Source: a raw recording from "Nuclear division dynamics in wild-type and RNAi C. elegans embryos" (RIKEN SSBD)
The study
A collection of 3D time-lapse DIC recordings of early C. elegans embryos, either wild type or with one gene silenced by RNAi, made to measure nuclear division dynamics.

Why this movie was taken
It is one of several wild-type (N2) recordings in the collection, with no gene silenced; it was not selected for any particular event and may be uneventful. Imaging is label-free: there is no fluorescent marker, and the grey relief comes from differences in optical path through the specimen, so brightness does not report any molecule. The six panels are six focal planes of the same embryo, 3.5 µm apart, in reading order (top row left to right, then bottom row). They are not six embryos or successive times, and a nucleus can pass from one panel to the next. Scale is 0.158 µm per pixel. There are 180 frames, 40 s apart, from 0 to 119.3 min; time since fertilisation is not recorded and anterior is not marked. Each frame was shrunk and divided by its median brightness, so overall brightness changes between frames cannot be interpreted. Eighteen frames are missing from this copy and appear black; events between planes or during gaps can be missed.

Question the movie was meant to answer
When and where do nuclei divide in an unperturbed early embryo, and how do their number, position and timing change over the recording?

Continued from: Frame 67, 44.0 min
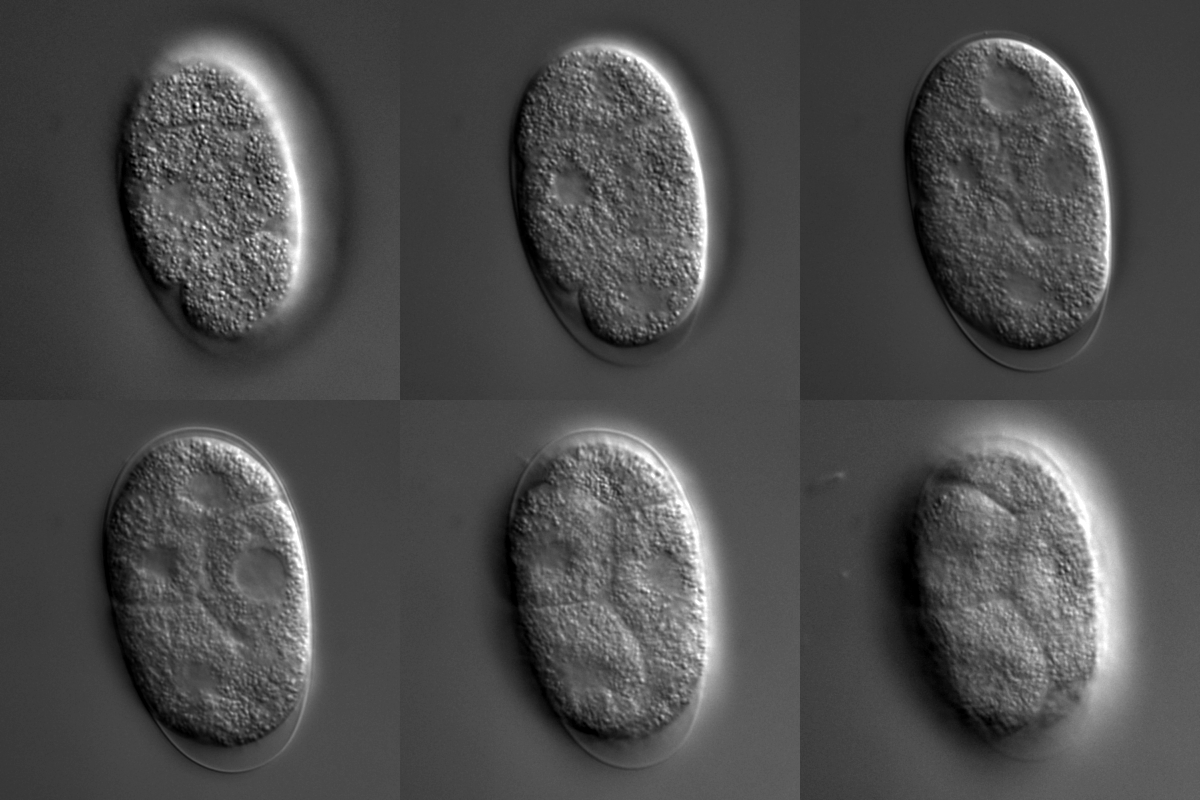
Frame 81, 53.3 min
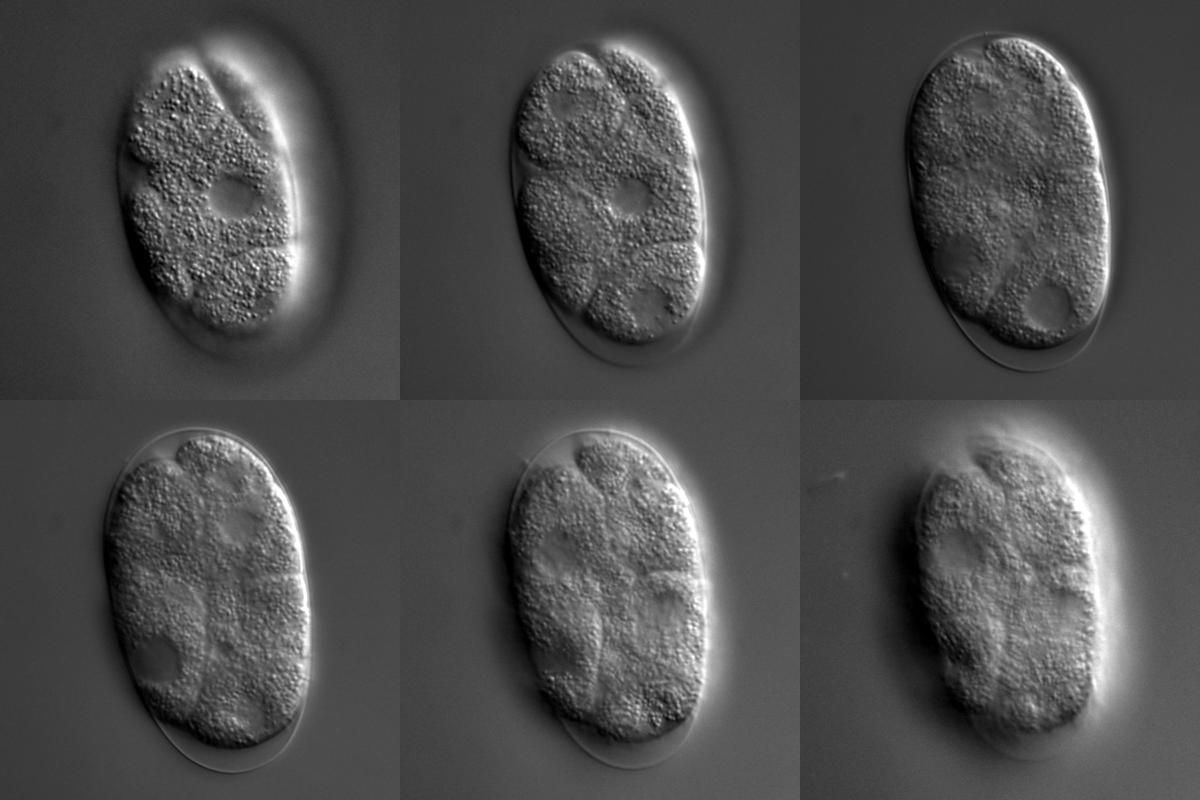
EMS and then P2 have divided, so the two daughters of P1 complete their cycle about 4 min apart and the embryo is passing from six to eight cells. EMS's crisp nucleus gives way to a longitudinally stretched clearing by 47.3 min, probably a spindle near metaphase or anaphase. A furrow notches the ventral flank by 48.7 min, and by 53.3 min a membrane separates nuclear clearings in anterior MS and posterior E. In other embryos, Wnt and SRC-1 signals from P2 orient this spindle and direct E toward gut fate; the orientation fits, but neither signal is visible.

P2 follows at the posterior pole. Its nucleus is still bounded at 49.3 min, diffuse by 50.7 min, and by 52.7 min a deep cleft splits the pole, probably its cytokinetic furrow. It parts a dorsal half, probably C, from a ventral half next to E, probably P3. At 53.3 min a nuclear clearing is evident in the dorsal half, but a complete membrane cannot be confirmed. P2's lag behind EMS repeats the delay of P1 behind AB in the germ-line branch.

The four AB granddaughters remain in interphase, including ABal with a large, sharp nucleus at the anterior pole. ABpl's nucleus shifts about 6 µm ventrally between 48.7 and 53.3 min, so cells are rearranging around the new EMS daughters.

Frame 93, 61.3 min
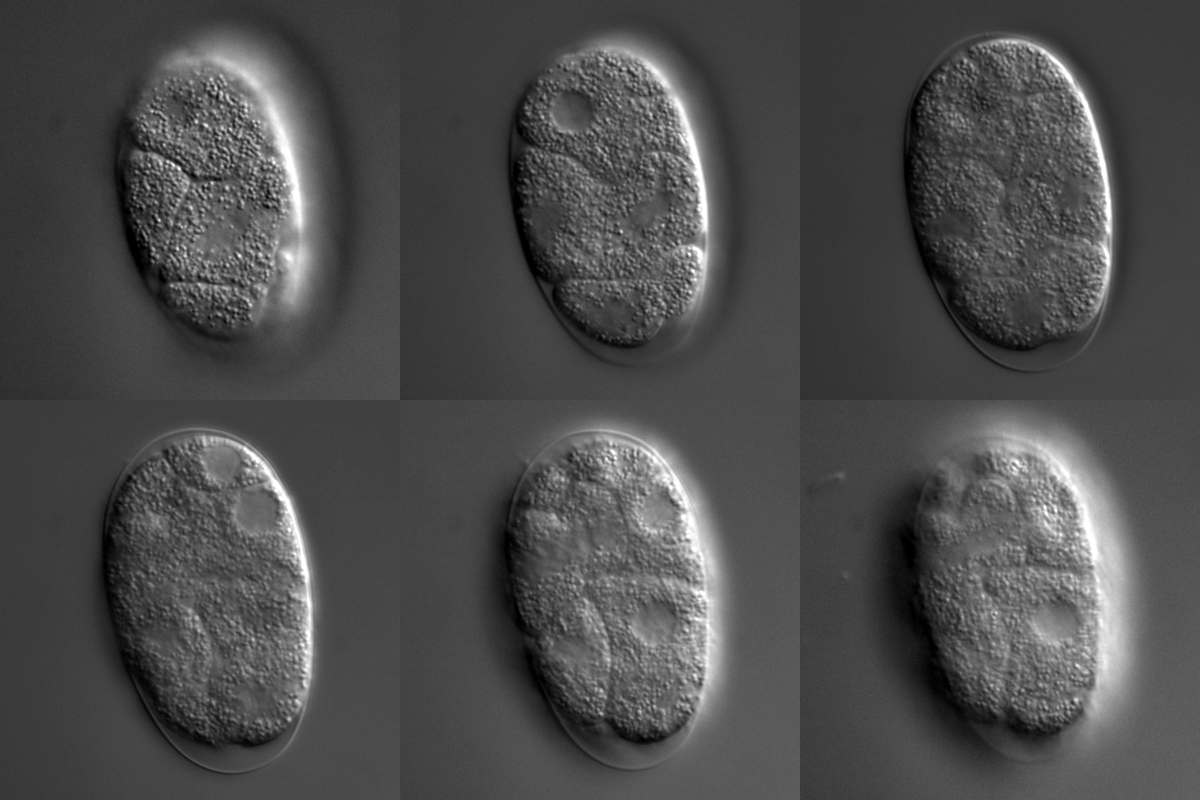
The embryo has reached eight cells, and its four AB cells now enter mitosis almost together. C and P3 occupy the posterior pole: a nucleus is plain in dorsal C, another stands in small, ventral P3, and a membrane separates P3 from E by about 55–57 min. P2's division is therefore complete.

The AB nuclei remain sharply bounded through about 59 min. ABal's and ABar's become diffuse at 60.0 min and ABpl's and ABpr's by 60.7 min, probably through envelope breakdown, so four cells spread from pole to pole and from left to right are only about one frame apart. By 61.3 min ABal has broadened across the anterior pole with a diffuse clearing inside, and a granule-poor band crosses deep ABpr, consistent with spindles. No AB cytokinesis is established yet. Such synchrony suggests that the AB cells inherited similar amounts of mitotic regulators, though none is visible here.

MS, E, C and P3 all keep crisp nuclei at 61.3 min, so the P1-derived cells lag this AB round. ABpl's nucleus has moved further ventrally, and the cleft between C and P3 closes in the shallow and middle planes while remaining as a notch deeper, consistent with contact re-forming after cytokinesis.

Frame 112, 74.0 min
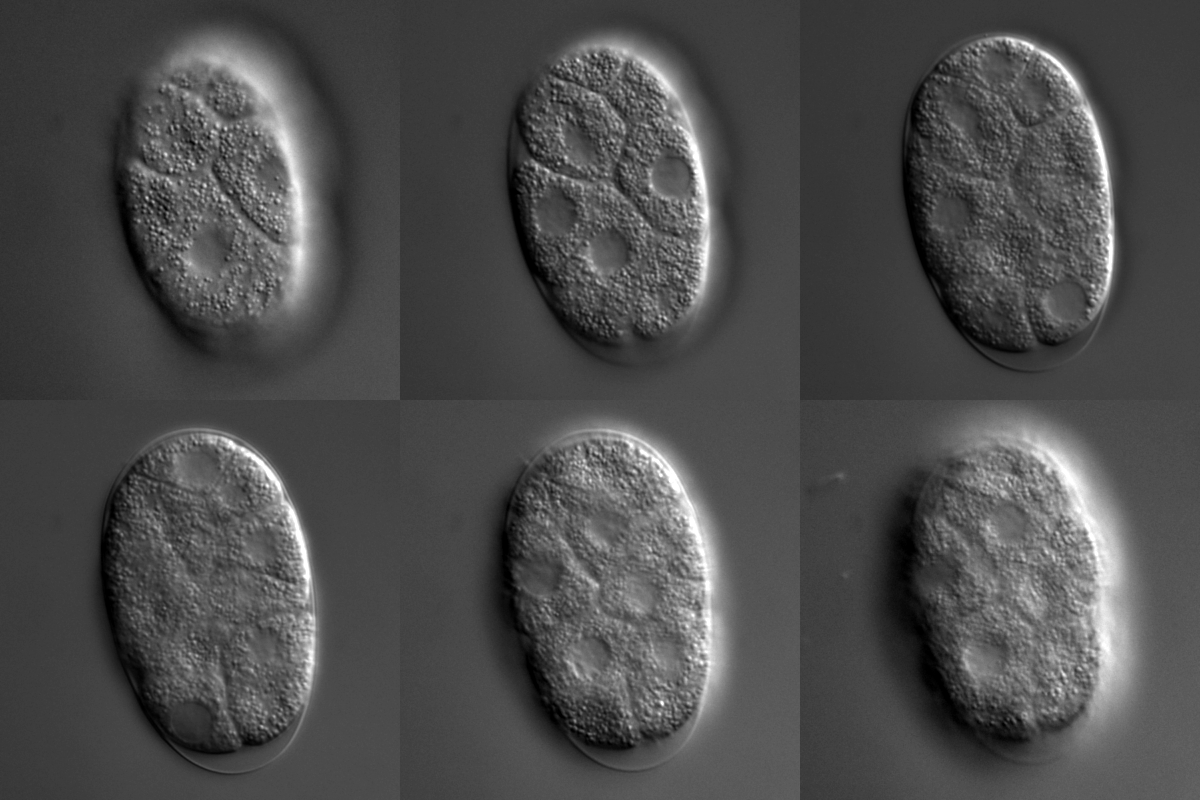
The embryo has finished the four-to-eight AB round and then divided MS and E, reaching about fourteen cells. A cleft opens at the anterior pole at 62.0–63.3 min and separates two nuclei by 64–65.3 min, so it is probably ABal's cytokinetic furrow. By 65–66 min paired nuclei can be assigned to all four AB cells, with membranes between ABpl's daughters and their neighbours by 67–68 min. The whole round took about 5 min.

The endomesoderm follows about 8 min behind AB. MS's nucleus, on the ventral side near mid-length, loses its outline around 68.7 min, and E's, posterior to it, around 69–70.7 min; both clearings stretch. A notch cuts the ventral flank in MS territory by 70.7 min, and two nuclei about 10 µm apart replace MS's by 72–74 min, while two also stand in E's territory. The sisters MS and E thus remain nearly synchronous.

Dorsal-posterior C keeps a crisp nucleus until about 72.7 min, then looks larger and softer at 74.0 min, perhaps nearing mitosis. P3's nucleus is still intact at the posterior pole. This order gives eight AB cells, two MS and two E daughters, C and P3, which fits the roughly 12–14 nuclei distinguishable across the planes.

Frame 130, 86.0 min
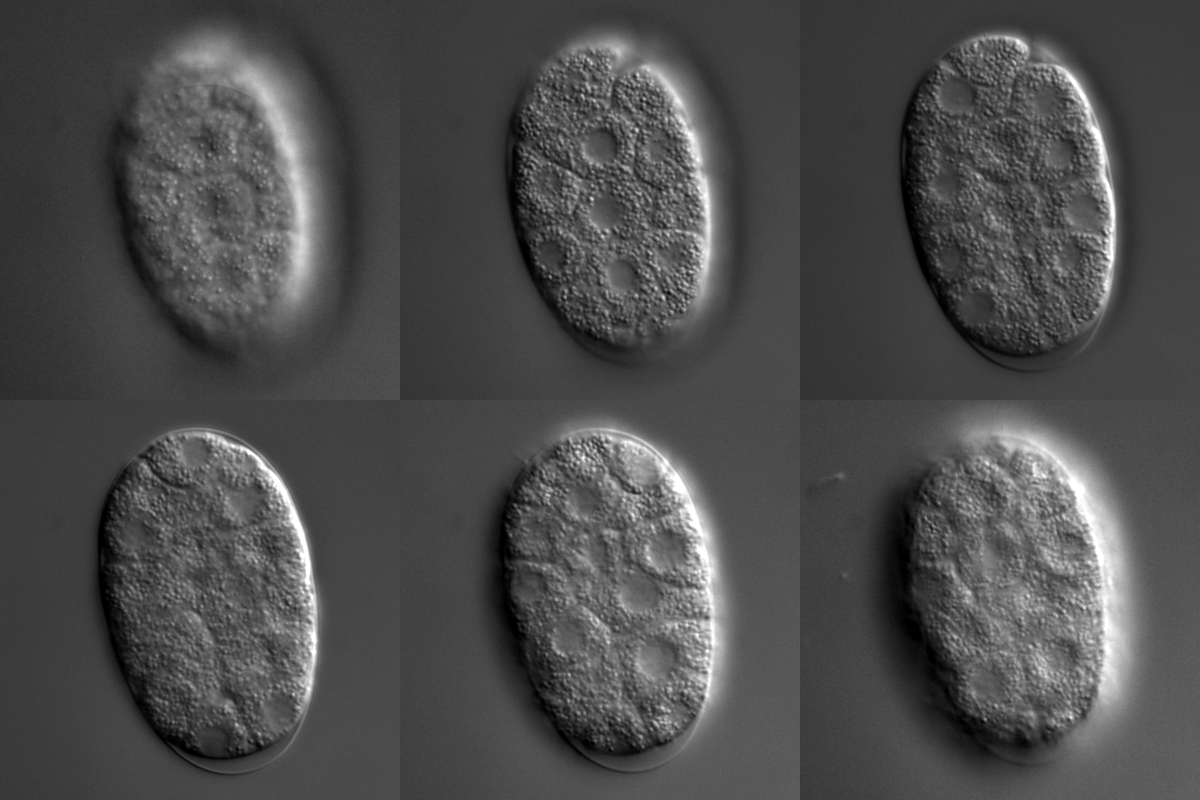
The embryo divides C, then the whole AB lineage in a tightly synchronous wave, and then probably P3, reaching the low twenties in cell number without visible growth. C's softened nucleus stretches by 75.3 min, a notch cuts the dorsal-posterior flank at 76.0 min, and two nuclei stand there by about 78 min.

All eight AB nuclei that I can follow stay sharp to about 79.3 min and lose their outlines between 80.0 and 80.7 min, at both poles and on both sides, about 20 min after the previous AB round. Clearings then stretch, including a longitudinal one near the presumed left surface at 80.0 min, and new boundaries cross these cells by 82–83 min. The two MS and two E daughters keep crisp nuclei meanwhile, so the synchrony belongs to the lineage rather than to the whole embryo.

P3's nucleus at the posterior pole disappears at about 80 min, and small nuclei occupy this region by 84–86 min, probably after its division into D and P4. A cleft at the same pole, slight before 80 min, is deep by 82.0 min; it separates P3's territory from a ventral neighbour, probably an E daughter. At 86.0 min compact nuclei, many about 5 µm across versus roughly 6 µm before, show that most cells are back in interphase. The shallowest plane has lost focus, so nuclei missing there are not evidence of mitosis.

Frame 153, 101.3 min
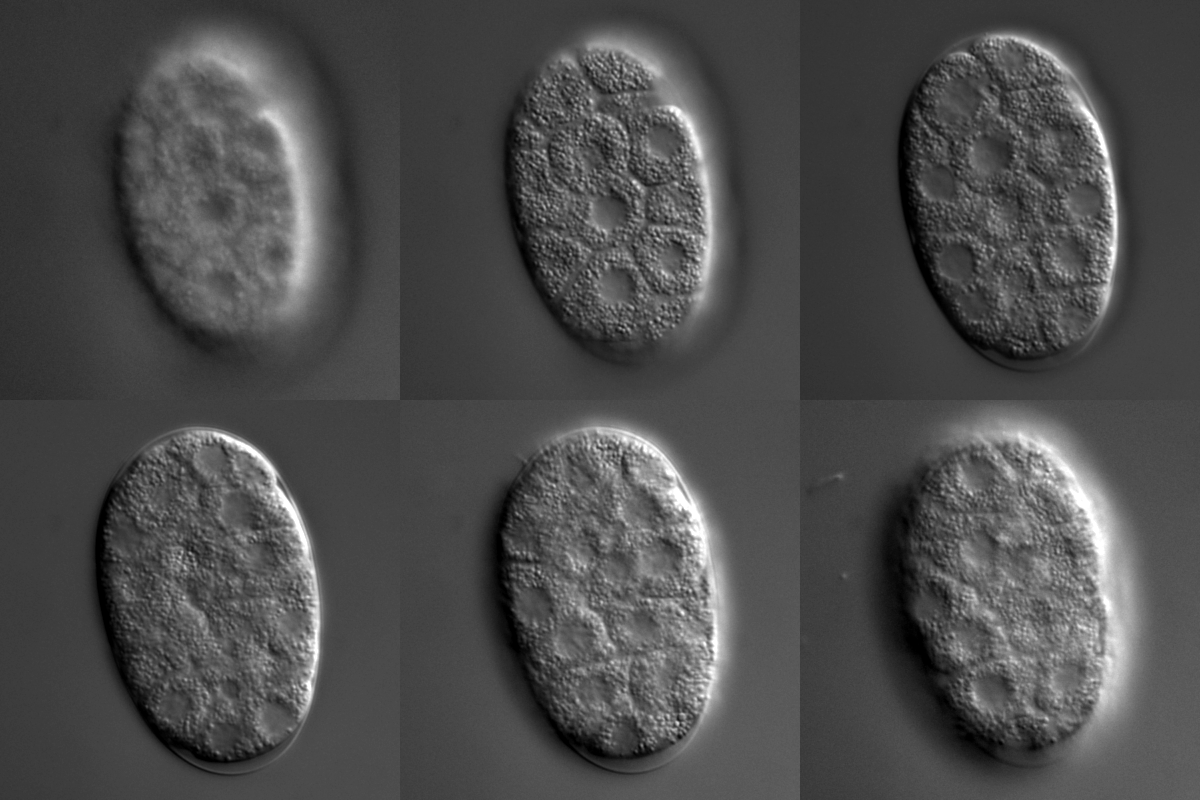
The embryo is mostly in a longer interphase, interrupted by division of the two MS daughters, which brings it to about 26 cells. Their nuclei lie on the ventral side, from mid-length toward the anterior, and remain visible at 88.6 min. They lose their outlines at about 92–95 min. The margin bulges beside a sharp ventral notch, and two transverse boundaries cross this region by 96.7 min, with smaller nuclei between them. The notch then relaxes, consistent with mitotic rounding, cytokinesis and renewed adhesion. The MS daughters therefore took about 25 min per cycle, whereas the E daughters, made in the same few minutes, still show crisp nuclei. In other embryos this gap between MS and E daughters depends on WEE-1.1 (PMC4152275).

AB nuclei remain sharp at 101.3 min, about 20 min after their last round, so their cycle has lengthened. One dorsal-posterior nucleus looks blurred there and may be nearing mitosis; its position fits a C daughter.

The posterior cleft closes by about 93–95 min, while a step forms on the adjacent ventral flank near the E cells. The more anterior E nucleus shifts slightly inward, from about 6.5 to 8.5 µm from the ventral margin. In other embryos E cells begin to ingress at the 26-cell stage (PMC3583717), but this small shift alone does not establish it.

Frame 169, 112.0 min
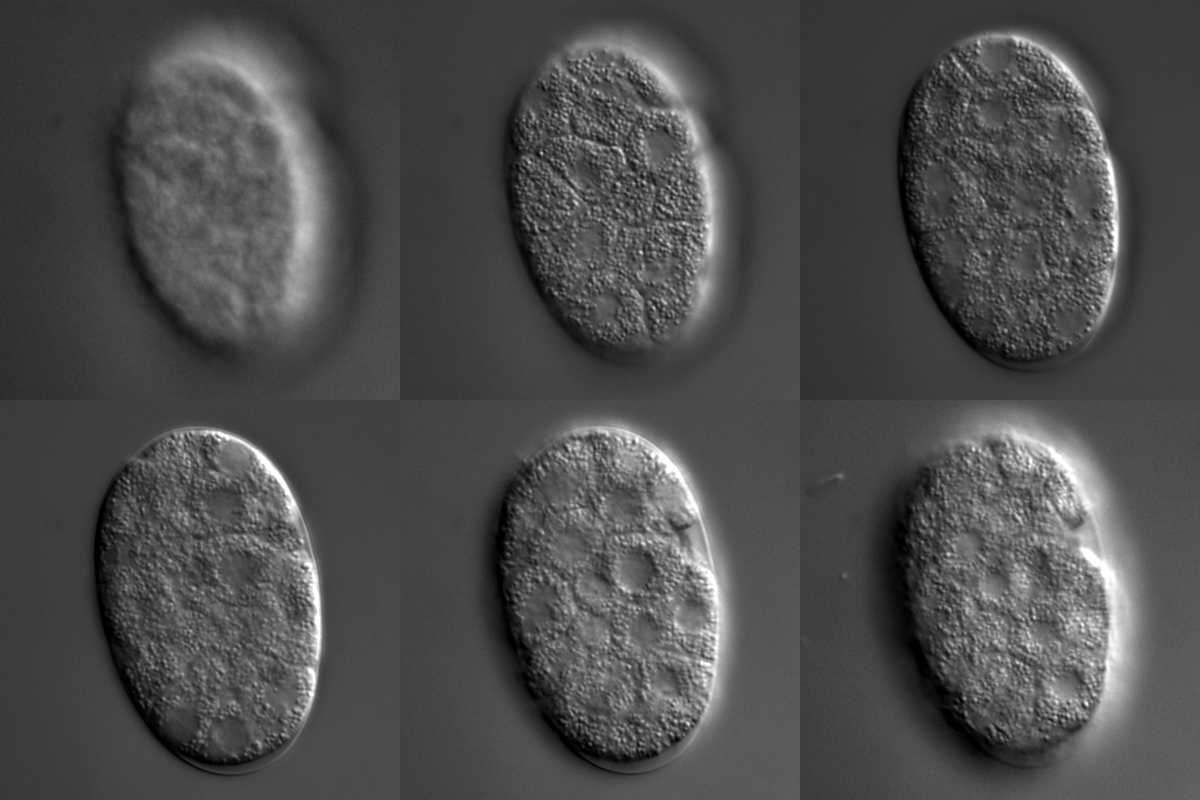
The embryo first divides the two C daughters, then starts the AB round from sixteen toward thirty-two cells, while the gut precursors withdraw into its interior. Two dorsal-posterior nuclei near the presumed left surface, which descend by position from C, are lost at about 104–104.7 min. Cells there round up and new boundaries appear by 104.7–106.7 min, about 28 min after C divided.

AB nuclei elsewhere stay sharp through 108.6 min, then lose their outlines from about 110.7 min, and many are diffuse by 112.0 min. This is about 31 min after the previous AB round, against about 20 min for the earlier ones. The cycle has lengthened, yet the AB cells examined still enter mitosis within about 2 min of each other. Completed cytokineses are not resolved.

Two large posterior nuclei stay crisp at 112.0 min. They can be followed back to E's daughters, and their persistence fits the extended Ea and Ep cycle in other embryos (PMC4152275). The more anterior one moves inward, from about 8.5 to 13 µm from the ventral margin, and the other shifts by 2–3 µm the same way. Other nuclei now lie between the first and the margin, and a cleft opens beside these cells on the posterior-ventral flank by 110–112 min. This is probably E-cell ingression, the first movement of gastrulation; the covering membranes are not resolved.

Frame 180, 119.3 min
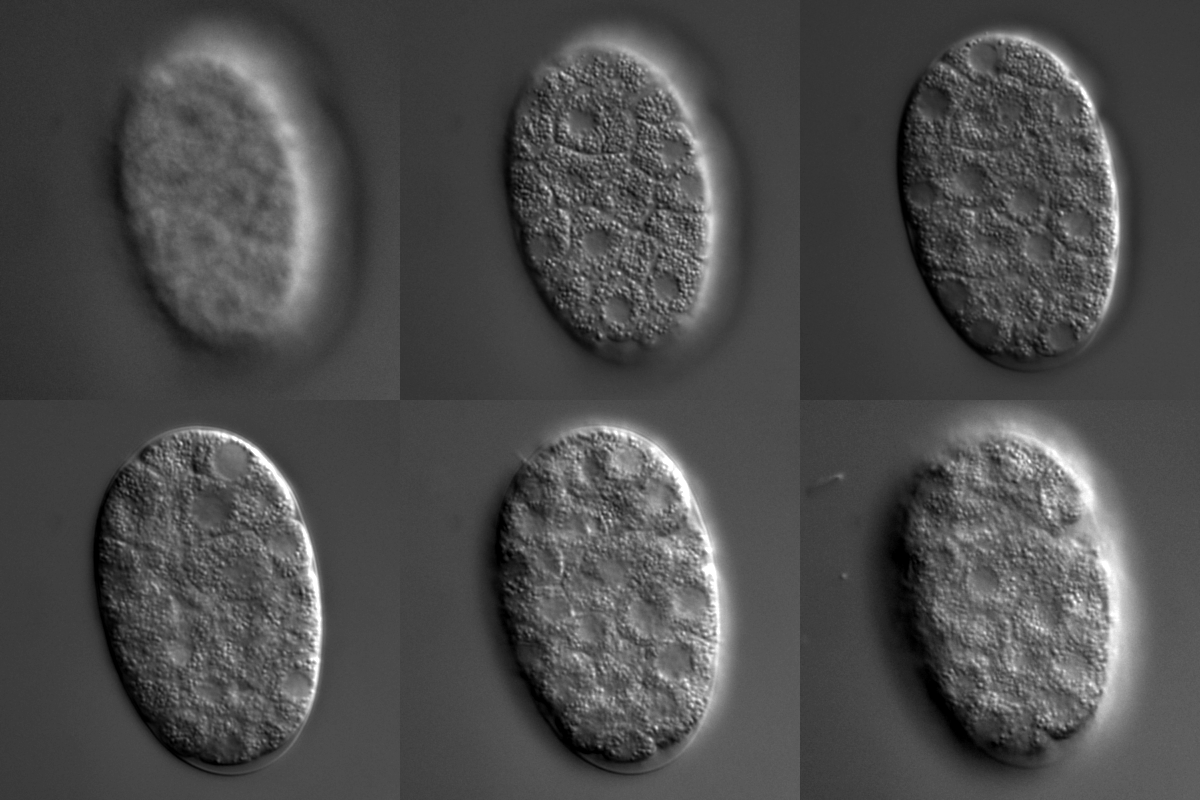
The embryo is finishing the AB16-to-AB32 round, and most of its cells are re-forming nuclei. Compact nuclei are present in anterior cells near the presumed left surface by 116.0 min, and the next plane inward, mostly diffuse at 112.0 min, holds about ten by 118.0–119.3 min. Many are about 4 µm across, so repeated cleavage is still partitioning the original cytoplasm without embryo growth.

The two E daughters behave differently. Both keep large nuclei through the AB mitoses and lie near the middle of the embryo's depth and width, in its posterior half. The more anterior one continues inward, to about 15 µm from the ventral margin by 118.0 min, and becomes sharpest one plane nearer the embryo's centre. It then loses its outline at 118.7–119.3 min, probably entering mitosis about 49 min after E divided, roughly twice the 25 min taken by the MS daughters. Its sister keeps a crisp nucleus, 5–6 µm across, at 119.3 min. In other embryos Ea and Ep divide only after they have moved inside, and this movement supports ingression here.

The posterior-ventral cleft mostly closes, remaining as a deep notch beside a rounded cell, consistent with neighbours spreading over the gap. AB32 with four MS, four C and two E cells, D and P4 would make about 44 cells, but overlap between planes prevents an exact count.

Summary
A wild-type zygote turns an asymmetric first cleavage into lineages with different cycle timing, whose spindles and contacts then arrange the embryo. The pronuclei meet by 4.0 min, as the pseudocleavage furrow begins to regress. The pair centres by about 8 min, loses its envelopes by 9.3 min and cleaves into AB and P1 by about 14.7 min. AB enters mitosis first (24.0–26.7 min), followed by P1 (about 28 min). The skewed AB spindle places ABp beside P1, giving the four-cell diamond. ABa and ABp enter mitosis near 40 min, EMS near 46–47 min and P2 near 50 min, so that about eight cells exist by 55 min. Three further AB rounds start at about 60, 80 and 111 min. Between them MS and E divide at 68–72 min, C at 75–78 min, P3 probably at 80–84 min, the MS daughters at 92–97 min and the C daughters at 104–107 min. The two E daughters instead move inward and keep interphase nuclei until the first enters mitosis near 119 min.

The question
The movie answers the question well for order and timing, less well for exact number. At 26.7 min AB's transverse mitotic clearing contrasts with P1's intact nucleus, showing AB's lead of roughly 2 min. At 44.0 min the AB daughters have paired clearings while EMS and P2 keep nuclei; EMS furrows at 48.7 min and P2 at about 52.7 min. Within the AB lineage the nuclei followed disappear within about 1–2 min of each other in each round, although the interval lengthens from about 20 to 31 min, so synchrony belongs to lineages and asynchrony lies between them. Nuclei number about 14 at 74.0 min; roughly 24 at 86 min, 26 at 97 min and 44 at the end are inferred from the divisions seen rather than counted. Coarse planes, missing frames and overlap limit exact times, and lineage names after eight cells rest on position and continuity.

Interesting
1. The presumed maternal pronucleus travels about 7 µm in 2.7 min, then 12 µm in 1.3 min. This could mark a switch from slow, flow-assisted movement to dynein transport on sperm-aster microtubules. The speed change is fairly secure, its cause is not. Track labelled pronuclei and tubulin, with and without dynein depletion.

2. The ABa–ABp boundary becomes offset by at least 10 µm across depth at 42.7–44.0 min, perhaps establishing left–right asymmetry through chiral cortical flow. The offset is fairly secure; handedness depends on stack direction. Image labelled myosin and membranes, and perturb RhoA or formin CYK-1.

3. The two E daughters keep their nuclei about twice as long as the MS daughters (about 49 versus 25 min for the first to divide), and one moves from about 6 to 15 µm from the ventral margin before entering mitosis. The long cycle may give the gut precursors time to ingress before they divide. The timing and movement are fairly secure; that one enables the other is a guess. Image membranes and myosin in embryos lacking WEE-1.1, whose E daughters divide early, and ask whether ingression is still complete.

